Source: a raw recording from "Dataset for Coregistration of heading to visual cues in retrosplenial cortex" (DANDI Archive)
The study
The authors image calcium activity in mouse retrosplenial cortex, in local neurons or incoming axons, to ask how this region aligns the sense of heading with visual landmarks. Awake, head-fixed mice walk with the floor of an air-floated circular chamber with wall cues; a motor turns it, changing heading relative to the cues while the head stays still.

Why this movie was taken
It is one of many recordings, from a session in which wall cues were swapped between recordings; this clip's cue set and lighting are not stated. Female mouse SKKS090 (TITL-GCaMP6s, Slc17a7-Cre) expresses GCaMP6s in excitatory neurons; cell bodies and neuropil are imaged by two-photon microscopy (920 nm), and the indicator brightens when a neuron fires. One fluorescence panel, 2.18 µm per pixel. The chamber is still at 0-3.8 s, then turns at about 20 degrees/s from 3.9 to 53.7 s, returning to the starting heading at 21.6 and 39.3 s. The clip has 180 frames, about 0.3 s apart, each averaging 3 raw frames, binned 2x2 and lightly smoothed, with fixed contrast. It is an excerpt (raw frames 6209-6748 of 7550), with no motion or bleaching correction.

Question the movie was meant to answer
Does the activity of retrosplenial neurons vary with chamber movement or the mouse's heading relative to the chamber, and if so, in which cells and when?

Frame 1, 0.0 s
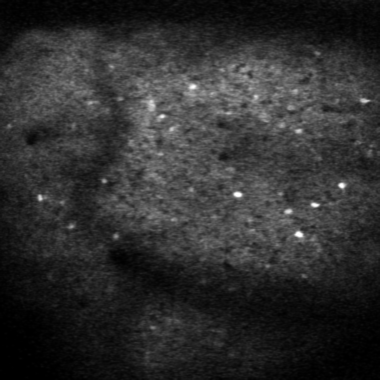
Retrosplenial cortex is at rest in a stationary chamber, with a sparse set of excitatory neurons standing out from a dimly glowing neuropil. GCaMP6s sits in the cytoplasm of these Slc17a7-positive cells. Spikes open voltage-gated calcium channels, calcium binds the indicator, and the soma brightens within a few hundred milliseconds, then fades over a second or more, so each frame reports recent rather than instantaneous firing. The diffuse signal between somata comes from the intermingled dendrites and axons of labelled cells. The broad dark bands are probably shadows of surface vessels, whose blood absorbs light, and the small dark spots are probably vessels in cross-section, unlabelled cells or nuclei.

From other work, this region receives head-direction signals from the anterior thalamus and visual input from cortex, which suits it to anchoring heading to landmarks. Rotating the chamber shifts the cues while the head stays fixed, so visual heading changes without matching vestibular input.

About a dozen somata are clearly bright now, several strongly, while most of the population is near baseline. One frame cannot tell whether these cells have just fired, prefer this starting heading, or are simply bright from high indicator expression. Whether they dim and return with heading will help decide.

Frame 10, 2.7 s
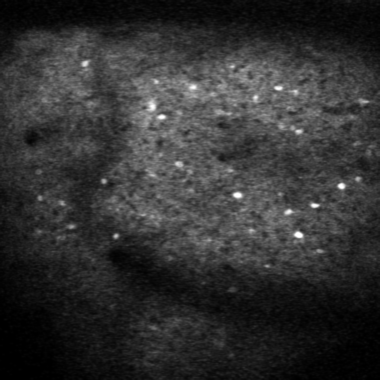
Individual retrosplenial neurons are switching activity on and off while the chamber is still, so this turnover cannot be a response to rotation. One soma in the densely labelled central tissue brightens by about 1.2 s and stays bright, consistent with continued firing or slow indicator decay. Two others rise later, around 1.8-2.7 s: one across the vertical vessel shadow and one in the central neuropil. Meanwhile a soma on the far side of that shadow dims over a couple of seconds, as expected when spiking slows and calcium is cleared. Because neighbours do not change together, tissue movement or a global brightness change is unlikely to explain this.

The five brightest somata show no clear change, but several sit at the top of the display range, where modest rises and falls in calcium would be hidden. They could be firing persistently, for the present heading or otherwise, or simply have high resting fluorescence. The asynchronous changes probably reflect ongoing internal activity or behaviour such as stepping, setting a baseline against which rotation-linked responses must be judged.

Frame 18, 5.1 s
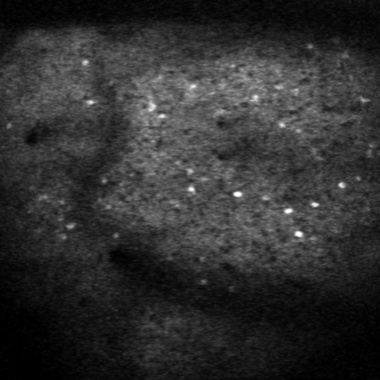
Retrosplenial neurons change which cells are active as the chamber begins to turn, but much of the change starts too early to be driven by rotation. One upper soma and one central soma lose signal between 3.0 and 3.9 s, as expected when firing slows and calcium is cleared, and a soma just beside the central one is already rising by 3.6 s.

Other neurons come on after the 3.9 s onset. A soma right of centre strengthens by 4.2 s; a central one, only faint before, climbs steadily to 5.1 s; and one beside the vertical vessel shadow appears by 4.8 s. These scattered cells could be responding to visual motion, the new heading (about 24 degrees away by now) or a change in walking, but one occurrence cannot separate these from chance.

Neuropil shows no obvious surge, arguing against a strong population-wide response. The five brightest somata remain bright, which fits broad tuning, tonic firing or high resting fluorescence.

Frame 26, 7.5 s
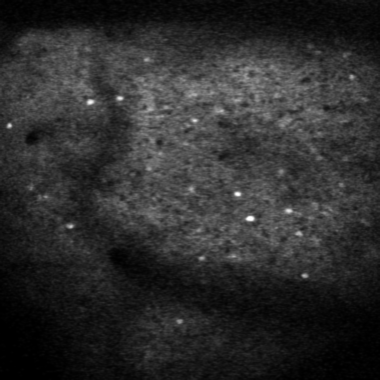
Retrosplenial cortex drops much of its active set in the seconds after the chamber starts turning, as it goes from about 24 to 73 degrees. Three of the five brightest somata fade between about 5.4 and 7.2 s, two of them nearly to background, while a fourth dims only modestly and the fifth stays bright. In the three, high resting fluorescence cannot explain most of the signal, so they were probably firing until recently and calcium is now being cleared. They are not alone: from 5.1 to 6.9 s about twice as many somata lose signal as gain it.

Other neurons come on. The strongest, beside the fifth cell, is faint at 6.0 s (about 43 degrees), bright by 6.6 s and still bright at 7.5 s, so it is probably still firing. One in the vertical vessel shadow and one at the far edge of the tissue brighten by 6.6 s.

Neuropil barely changes, so bleaching is unlikely. The tissue shifts by about 2 µm near 4.5-5 s and its fine texture changes more than usual around 5-6 s, so a small focus change may contribute; running mice often displace the focal plane [PMC7318612]. A handover between heading-tuned cells fits, but so do walking or elapsed time. Heading tuning predicts that the faded cells revive near 21.6 s and the strongest newcomer near 24 s.

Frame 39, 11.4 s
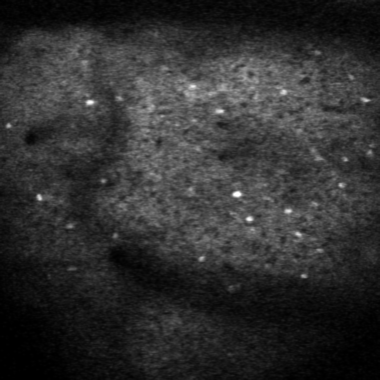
Retrosplenial cortex continues to pass activity between scattered neurons as the chamber turns from about 73 to 152 degrees. A central soma and the one just across the vertical vessel shadow lose signal by 8.7 and 10.2 s respectively, and a cell beyond the lower vessel shadow fades by 9.6 s, as expected when firing slows and calcium is cleared. An upper-central neuron, faint at 8.7 s, is clearly active by 9.6-10.2 s (about 116-128 degrees). One beyond the vertical shadow turns on by 10.2 s, and two more upper somata rise only by 11.4 s.

In the bright central pair, one cell strengthens by 8.1 s and stays strong while its neighbour weakens by 9.6 s. They therefore do not share a common drive or a focus shift, and the stronger one is probably still firing.

Neuropil stays steady. Staggered onsets fit different preferred headings better than one shared response to motion, but walking or spontaneous turnover could also produce them. Heading tuning predicts that the upper-central cell returns near 27-28 s.

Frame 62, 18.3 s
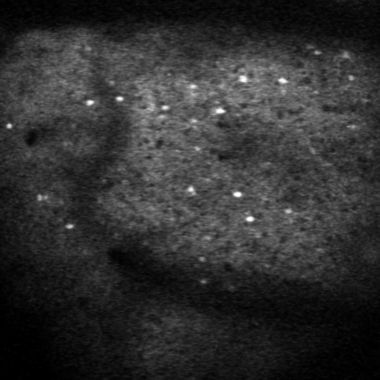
Retrosplenial cortex keeps recruiting different neurons as the chamber turns from about 152 to 293 degrees, while cells on the far side from the vertical vessel shadow fall quiet. Several of those somata, including one below and beyond the bright central pair, fade over the first few seconds, consistent with slowing spikes and calcium clearance. A neuron beyond the lower end of the vertical shadow is bright by 15.0 s, and an upper-central soma strengthens then and stays bright, so it is probably still firing. Another nearby is clear by 17.1 s. Two strong upper neurons appear only between 17.1 and 18.3 s (about 268-293 degrees), perhaps through shared input or coincidence.

The weaker member of the central pair dips by 13.8 s, then recovers by 15.0 s. Its fluctuations could reflect walking or bursty firing and do not suggest simple narrow heading tuning.

Steady neuropil again argues against a global surge. If heading drives the late upper pair, both should return near 35-36 s.

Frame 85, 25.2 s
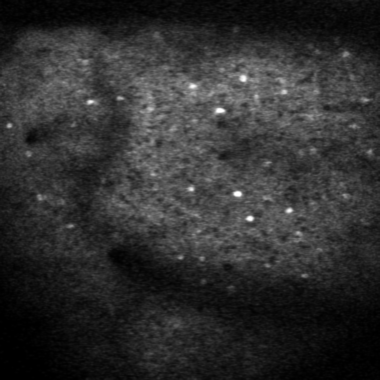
Retrosplenial cortex completes its first full turn and passes through the starting heading at 21.6 s, restoring only part of the set of neurons active at the start. Among the initially brightest cells, the one beyond the central pair, which had dimmed by about half, is strong again by 22.2 s, and the one below it recovers to roughly half its starting signal by 24 s. The other two that faded after rotation began stay near neuropil. Narrow tuning to the starting heading is therefore unsupported for those two and only weakly supported for the recovering cells, both of which also brightened at other headings during the first lap. Walking, internal state or unreliable responses remain possible.

Smaller handovers continue. Two strong upper neurons lose most of their signal by 21.6 s, while another upper cell is clear by 20.7 s (about 341 degrees), strongest around 22.8-24.0 s and weaker by 25.2 s. One beyond the vertical shadow, one toward the far side and one near the lower vessel shadow rise around 21.6-22.5 s, no more than the usual rate of turnover.

The central pair and several upper neurons stay bright from about 293 to 73 degrees, so they probably keep firing across many headings. Neuropil remains steady.

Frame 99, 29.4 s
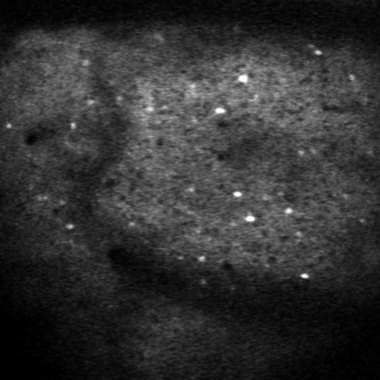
Retrosplenial cortex keeps changing which scattered excitatory neurons fire as the chamber turns from about 73 to 159 degrees. A neuron near the lower vessel shadow is weak through 27.9 s, then brightens sharply by 28.8 s (about 146 degrees). An upper neuron toward the opposite end from the vertical shadow is clear by 29.4 s. Beyond that shadow, one soma that had been strong for most of the rotation fades by 26.7 s, another peaks near 27.9 s and wanes, and a third rises by 29.4 s, so calcium entry and clearance are not shared among them.

One strong upper neuron dips by 27.3 s, then recovers by 29.4 s, while a nearby upper-central one holds through 27.9 s before fading. The second is the cell expected to return at 27-28 s if heading drives it. It is indeed bright then, but it was already bright at 25.2 s and shows no fresh onset, so it gives little support for heading tuning. The central pair stays active and neuropil steady, so broad, persistent firing coexists with brief responses.

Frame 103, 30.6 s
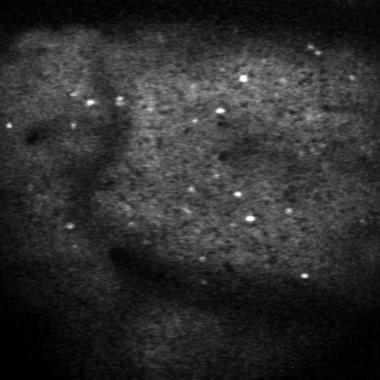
Retrosplenial cortex recruits a small cluster of neurons around the vertical vessel shadow as the chamber turns from about 159 to 183 degrees. One soma beyond the shadow, silent until now, appears by 29.7 s and is already weakening by 30.6 s, which suggests a short burst. Another at the shadow's edge rises by 30.0 s and holds. A third, strong for most of the rotation but dimmer since about 27 s, brightens again at 30.3 s, so it is resuming firing and not joining for the first time. Their closeness could reflect shared local input, but the staggered onsets and different histories argue against a single common drive.

Elsewhere, a soma beside the central pair and one near the lower vessel shadow lose signal over the same second, as expected when calcium is cleared after firing slows. In the close pair at the upper far edge, one cell weakens while its neighbour strengthens, so a uniform brightness change is an unlikely cause.

The central pair and two strong upper neurons stay bright, and neuropil shows no surge. Of the cluster, only the previously silent cell gives a clean heading test: tuning predicts its return near 47-48 s.

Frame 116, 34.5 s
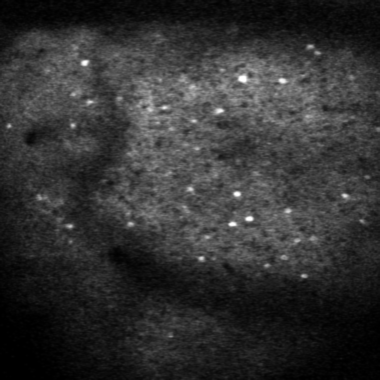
Retrosplenial cortex lets the cluster around the vertical vessel shadow quieten and recruits a larger, scattered set of neurons as the chamber turns from about 183 to 262 degrees. The soma at the shadow's edge is weak by 31.8 s, and its stronger neighbour dims from about 33 s without falling silent. That cell has dimmed and recovered before, so its firing waxes and wanes over many seconds. The briefly active third cell flickers up again near 32.4 s before fading.

Beyond the shadow's upper end, a neuron brightens by 31.8 s (about 207 degrees) and is strong by 33.3 s. An upper neuron and one toward the far side also emerge by 31.8 s and strengthen. A soma beside the central pair, faint since about 27 s, climbs from 32 s and becomes strong by 33.9 s (about 250 degrees), while several weaker cells above the lower vessel shadow follow from 33.3 s.

Staggered recruitment fits differing heading preferences, but the rise in active cells could also reflect walking or arousal. The central pair persists and neuropil changes little. Heading tuning predicts that the cell beyond the shadow returns near 49-51 s and the one beside the pair near 51-52 s.

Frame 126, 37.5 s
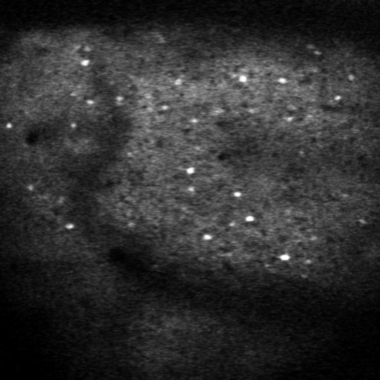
Retrosplenial cortex hands activity to a new set of scattered neurons as the chamber turns from about 262 to 323 degrees. A soma below the persistently bright central cells rises by 35.1 s and stays strong. One above the lower vessel shadow jumps from faint at 35.1 s to bright by 35.4 s (about 280 degrees), and a central one follows between 36.0 and 36.6 s (about 292-305 degrees). Their sustained signal suggests continued firing. A neuron at the vertical shadow's edge instead peaks around 35-36 s and fades.

The cell recruited beside the central ones near 33 s dims steadily, while an upper-central neuron is weak by 35.4 s, as expected when calcium clears after firing slows.

The predicted upper-pair return at 35-36 s is not clear: the two strongest upper cells were already bright, and weaker upper newcomers appear only by 36.6 s. Neuropil shows no surge. Heading tuning predicts that the neuron above the lower shadow returns near 53 s; the central newcomer's heading barely recurs before the clip ends.

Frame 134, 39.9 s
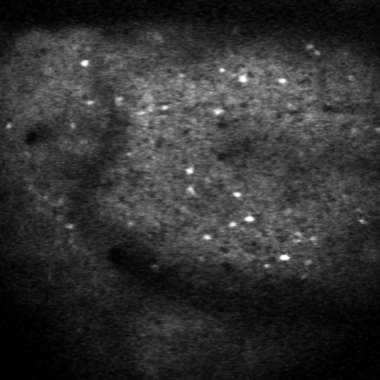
Retrosplenial cortex completes its second full turn, passing through the starting heading at 39.3 s, and again its neurons change one by one with no large group switching on there. An upper neuron beside the persistently bright upper cell emerges by 37.8 s and is clear by 38.4 s (about 330-341 degrees). A neuron below it strengthens from 38.4 s and becomes strong by 39.6 s. Both hold their signal, so they are probably still firing. The soma beside the lower central cell also strengthens by 38.4 s, and weak cells appear above the lower vessel shadow. One of these is an initially bright cell that partly recovered after the first lap; it again regains less than half its starting signal.

Meanwhile a central soma fades by 38.4 s, neurons toward the far side lose signal, and one beyond the vertical shadow's lower end dims gradually, as expected when firing slows and calcium clears.

The upper newcomer is not the neuron that appeared at about 341 degrees one lap earlier, which lies elsewhere and stays dark, so this onset does not support heading tuning. The weak return of the initially bright cell is suggestive at most, and walking cannot be excluded. Neuropil shows no surge, and several bright cells remain active across the lap boundary.

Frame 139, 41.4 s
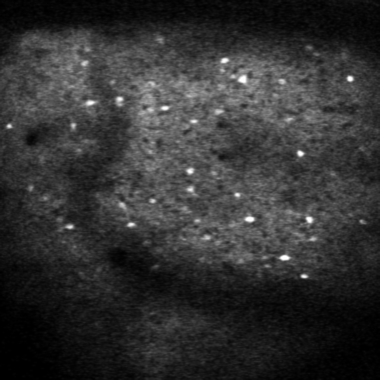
Retrosplenial cortex recruits a widely spaced group of excitatory neurons almost together just after the second lap, as the chamber turns from about 12 to 43 degrees. A soma between the central and far-side tissue is faint at 40.2 s and bright by 40.5 s. An upper neuron, one toward the upper far side and two near the lower far edge reach strong signal by about 40.8 s (roughly 30 degrees). All five stay bright to 41.4 s, so they probably keep firing. Weaker onsets follow, including one beside the lower vertical shadow by 41.1 s.

Other somata fade, among them an upper neuron and two in the lower central tissue. Neuropil shows no surge, so global brightening is unlikely. The tissue does shift by 1-2 µm around 40-41 s, and its fine texture changes more than usual, so a slight focus change may add to some gains and losses.

The tight timing suggests a shared trigger such as walking, which would also explain the tissue shift, or arousal or a passing cue. Two of the five also rose near this heading on the first lap, but the group did not assemble on the second, which argues against reliable heading tuning, and the clip ends before the heading recurs.

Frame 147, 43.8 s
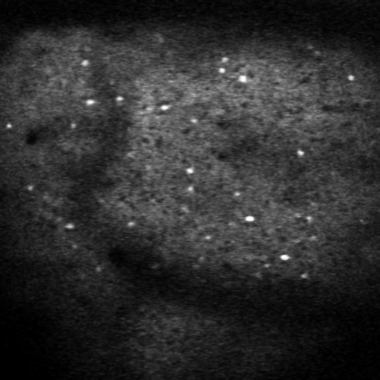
Retrosplenial cortex is winding down much of its recent burst of recruitment as the chamber turns from about 43 to 91 degrees, with losses now outnumbering gains. Two somata near the lower far edge dim markedly by 43.8 s, and the one between central and far-side tissue declines more slowly, while a strong neighbour near the same edge holds. The cells that came on almost together around 40.8 s therefore do not share one off-switch: a brief common trigger, such as a step or arousal, could have started them, with differing firing afterwards.

Weaker somata in the lower central tissue and an upper one also sink toward neuropil, some by 42.3-42.6 s, as calcium is probably cleared after firing slows.

Only a few cells gain. A soma beyond the upper vertical shadow strengthens by 42.6 s and stays bright, and an upper neuron brightens from about 42.3 s as its close neighbour fades, which argues against a focus shift. Persistent central cells remain bright, although the lower of two adjacent ones weakens slightly.

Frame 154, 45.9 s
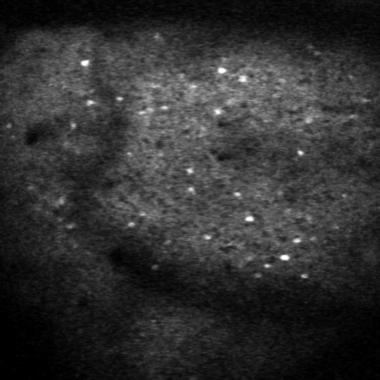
Retrosplenial cortex resumes exchanging active neurons as the chamber turns from about 91 to 134 degrees, with gains now balancing the losses. An upper-central neuron, barely above neuropil at 44.4 s, is clear by 45.0 s (about 116 degrees) and still bright at 45.9 s. It is not the upper-central neuron that came on at 116-128 degrees in the first lap. That cell lies nearby and rises only weakly here, from about 44.4 s (about 104 degrees), so any support for heading tuning in it is slight. Near the lower far edge, one soma emerges by 45.0 s and another strengthens by 45.9 s.

In the close upper pair, one cell brightens by 45.0 s as its neighbour sinks toward background. Beyond the vertical vessel shadow, the uppermost soma likewise strengthens while the one below it weakens, so a uniform brightness change is unlikely. The upper far-side cell from the 40.8 s burst fades markedly, probably as firing slows and calcium clears. The brightest lower central cells persist, and neuropil shows no surge.

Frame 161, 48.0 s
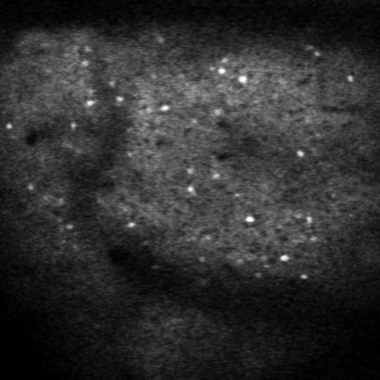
Retrosplenial cortex again raises some activity near the vertical vessel shadow as the chamber turns from about 134 to 177 degrees, but it does not rebuild the cluster of one lap earlier. A soma at the shadow's edge, weaker at 46.2-46.5 s, strengthens from 46.8 s and is clear by 47.4 s (about 165 degrees), while one just inside the central tissue rises by 46.8 s and stays strong. The edge soma belonged to the earlier cluster, but it has brightened and dimmed several times in every lap. The cluster's strongest member is simply bright throughout, and the one that had been silent before 29.7 s stays dark. The prediction of a return near 47-48 s therefore fails for the only cell that tested it cleanly, and heading tuning gains little support.

The uppermost soma beyond the shadow fades from 47.4 s, along with the upper-central neuron that came on at 45.0 s, so that cell's firing was brief. Several lower far-side somata also dim, probably as calcium clears. Elsewhere, an upper far-side neuron is bright by 47.4 s and a central one emerges at 47.7 s. Persistent lower cells hold and neuropil shows no surge, so these are cell-specific changes.

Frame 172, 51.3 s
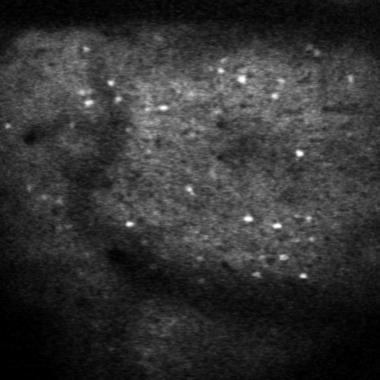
Retrosplenial cortex recruits several separate neurons as the chamber turns from about 177 to 244 degrees, and the cells expected back at these headings mostly stay quiet. Beside the persistent lower central cell, a soma barely visible at 49.2 s is bright by 49.8 s (about 213 degrees) and stays bright. It is not the cell recruited there around 32-34 s: that one lies on the opposite side of the persistent cell, about 100 µm away, and remains dark. The newcomer was itself silent one turn earlier, so it is no evidence for heading tuning. A neuron in the vertical shadow's upper part rises by 49.2-49.8 s and holds, while the cell beyond the shadow that was predicted to return near 49-51 s, a different one, fades.

Other responses are briefer: an upper neuron is bright at 49.8 s and wanes by 51.3 s, while one just below it emerges from 50.7 s. A far-side cell strengthens by 50.1 s. Two weak central somata sink into neuropil by about 49.8-50.7 s, and several cells beyond the shadow fade, probably as calcium clears. The tissue shifts by 2-3 µm from about 50 s, which may mean the mouse is moving. Neuropil is steady until the last frame, when it begins to rise.

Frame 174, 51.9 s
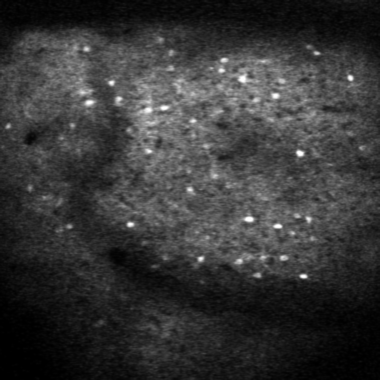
Retrosplenial cortex recruits many widely separated excitatory neurons within about 0.6 s as the chamber turns from about 244 to 256 degrees, the strongest joint onset so far, and the neuropil brightens with them. An upper neuron and two above the lower vessel shadow are rising by 51.6 s. By 51.9 s an upper far-side cell has brightened sharply, and several somata in the central tissue, including two near the vertical shadow, stand out. Neuropil gains about 14% between 51.0 and 51.9 s, far beyond its earlier fluctuations, so calcium is probably rising in the surrounding dendrites and axons as well as in somata.

The earlier burst came near 30 degrees, and about half the cells that joined it rise again over these seconds, roughly twice as many as chance predicts. The same cells joining at two headings point to a shared trigger, probably stepping or arousal.

The tissue jumps by about 3 µm at 51.3 s and its fine texture changes, so a focus change may exaggerate the recruitment. In awake mice, running often displaces the focal plane, although cell bodies are less affected by a few microns than small synapses [PMC7318612]. A shift alone should remove some cells as it adds others. Here almost all changes are gains, which favours real firing in at least the strongest newcomers.

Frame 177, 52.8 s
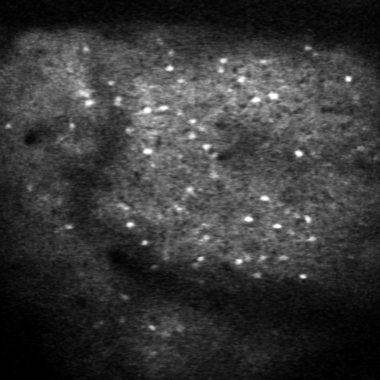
Retrosplenial cortex extends its joint recruitment in a staggered sequence as the chamber turns from about 256 to 274 degrees, and the surrounding neuropil peaks at about 18% above its usual level by 52.8 s. An upper neuron beside a persistent one is clear by 52.2 s. A central soma strengthens from 52.2 s, while a soma above the persistent lower central cells, faint at 51.9 s, is strong by 52.5 s. Another at the corner of the lower vessel shadow also rises. An upper cell and a second central one follow by 52.8 s, and a cell beyond the lower shadow appears by 52.5 s. Their sustained rises suggest continuing spikes and calcium entry.

Meanwhile a strong upper neuron and one at the vertical shadow's edge weaken. The tissue remains displaced, with altered fine texture, so a focus change may contribute, but the cell-by-cell timing favours real firing in many of these neurons.

The neuron above the lower shadow that was predicted to return near 53 s has instead stayed bright since about 35 s and is now dimming, so it offers no support for heading tuning. Broad recruitment together with a neuropil rise and tissue movement fits stepping or arousal better than heading.

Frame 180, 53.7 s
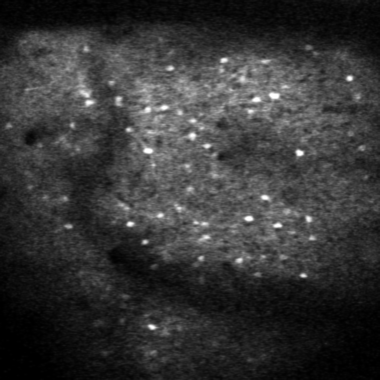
Retrosplenial cortex keeps exchanging active neurons up to the end of the clip, as the chamber turns from about 274 to 293 degrees, with neuropil easing only slightly from its peak. In the lower central tissue, a soma absent at 52.8 s emerges at 53.1 s and is clear by 53.7 s, with two weaker neighbours following from 53.4 s. An upper-central cell appears by 53.4 s, and others strengthen near the vertical shadow's edge and beyond the lower shadow. Meanwhile several upper somata and a lower central one fade, so part of the recent burst was brief.

The lower central newcomer was silent near this heading one lap earlier, so it is not a heading recurrence. Thin processes, probably dendrites, now show beside a persistent soma; they could be filling with calcium during the burst or be revealed by a slight focus change.

Across the clip, activity changes cell by cell, with occasional joint events but no reliable repetition by heading. Turning is recorded up to the last frame, so the clip cannot show what stopping does, and walking remains an alternative.

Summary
Retrosplenial excitatory neurons fire in a sparse, constantly changing set. Spikes admit calcium, GCaMP6s brightens within a few frames, and the signal fades over a second or more as calcium clears. Cells already switched on and off while the chamber was still (0-3.8 s). After rotation began, three of the five brightest somata faded by 7.5 s, while a newcomer beside the fifth came on near 6.3 s. Scattered neurons then exchanged activity through two laps and most of a third. Passing the starting heading revived the first set only in part at 21.6 s and hardly at all at 39.3 s. Joint onsets near 40.5-41 and 51.3-52.5 s came at different headings but shared more cells than chance predicts, suggesting a common trigger such as stepping or arousal. Neuropil was steady until 51 s, then rose about 18% with the second burst. By 53.7 s about twice as many somata were bright as at the start. Tissue shifts of 2-3 µm near 5, 40-41 and 50-51 s accompanied the largest turnovers, so focus changes may exaggerate them.

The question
The movie answers partly: activity varies greatly during rotation, but rotation or heading is not shown to cause it. At 18.3 and 53.7 s, both near 293 degrees, different cells are bright. The cells that came on beside a persistent lower central neuron near 32-34 and 49.8 s, at similar headings, are two different neurons on opposite sides of it. Predicted returns failed or were uninformative in most cells. Across the population, activity one turn apart (17.7 s) was no more alike than at a delay of about 23 s, whereas another mouse's recording shows a clear one-turn peak. One initially bright cell partly revived near both lap crossings, but also brightened elsewhere. With one rotation onset, no recorded stop and no walking record, movement and internal state remain alternatives.

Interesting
1. One central neuron comes on near 6.3 s and stays bright to the end, while its initially bright neighbour declines from about 40 s and is lost by 53.7 s. The first could carry a rotation or state signal. Both changes begin close to tissue shifts, so focus may contribute. Repeated starts and stops with walking tracked would test this.

2. The second joint recruitment includes a neuropil surge and the first does not, yet about half of the first event's cells joined the second. They could mark state changes of different strength recruiting an overlapping set. Confidence is moderate, because the tissue moved both times. Focus-corrected traces aligned to pupil and locomotion, compared with time-shuffled data, would test it.

3. An upper far-side soma is bright at 18.3, 37.5 and 53.7 s, but also near 6, 41-43 and 47 s, so it is not tuned to one heading. It joins both bursts and could report movement or arousal. Confidence is low. Many laps with walking recorded, reversed rotation and darkness would separate state from heading.

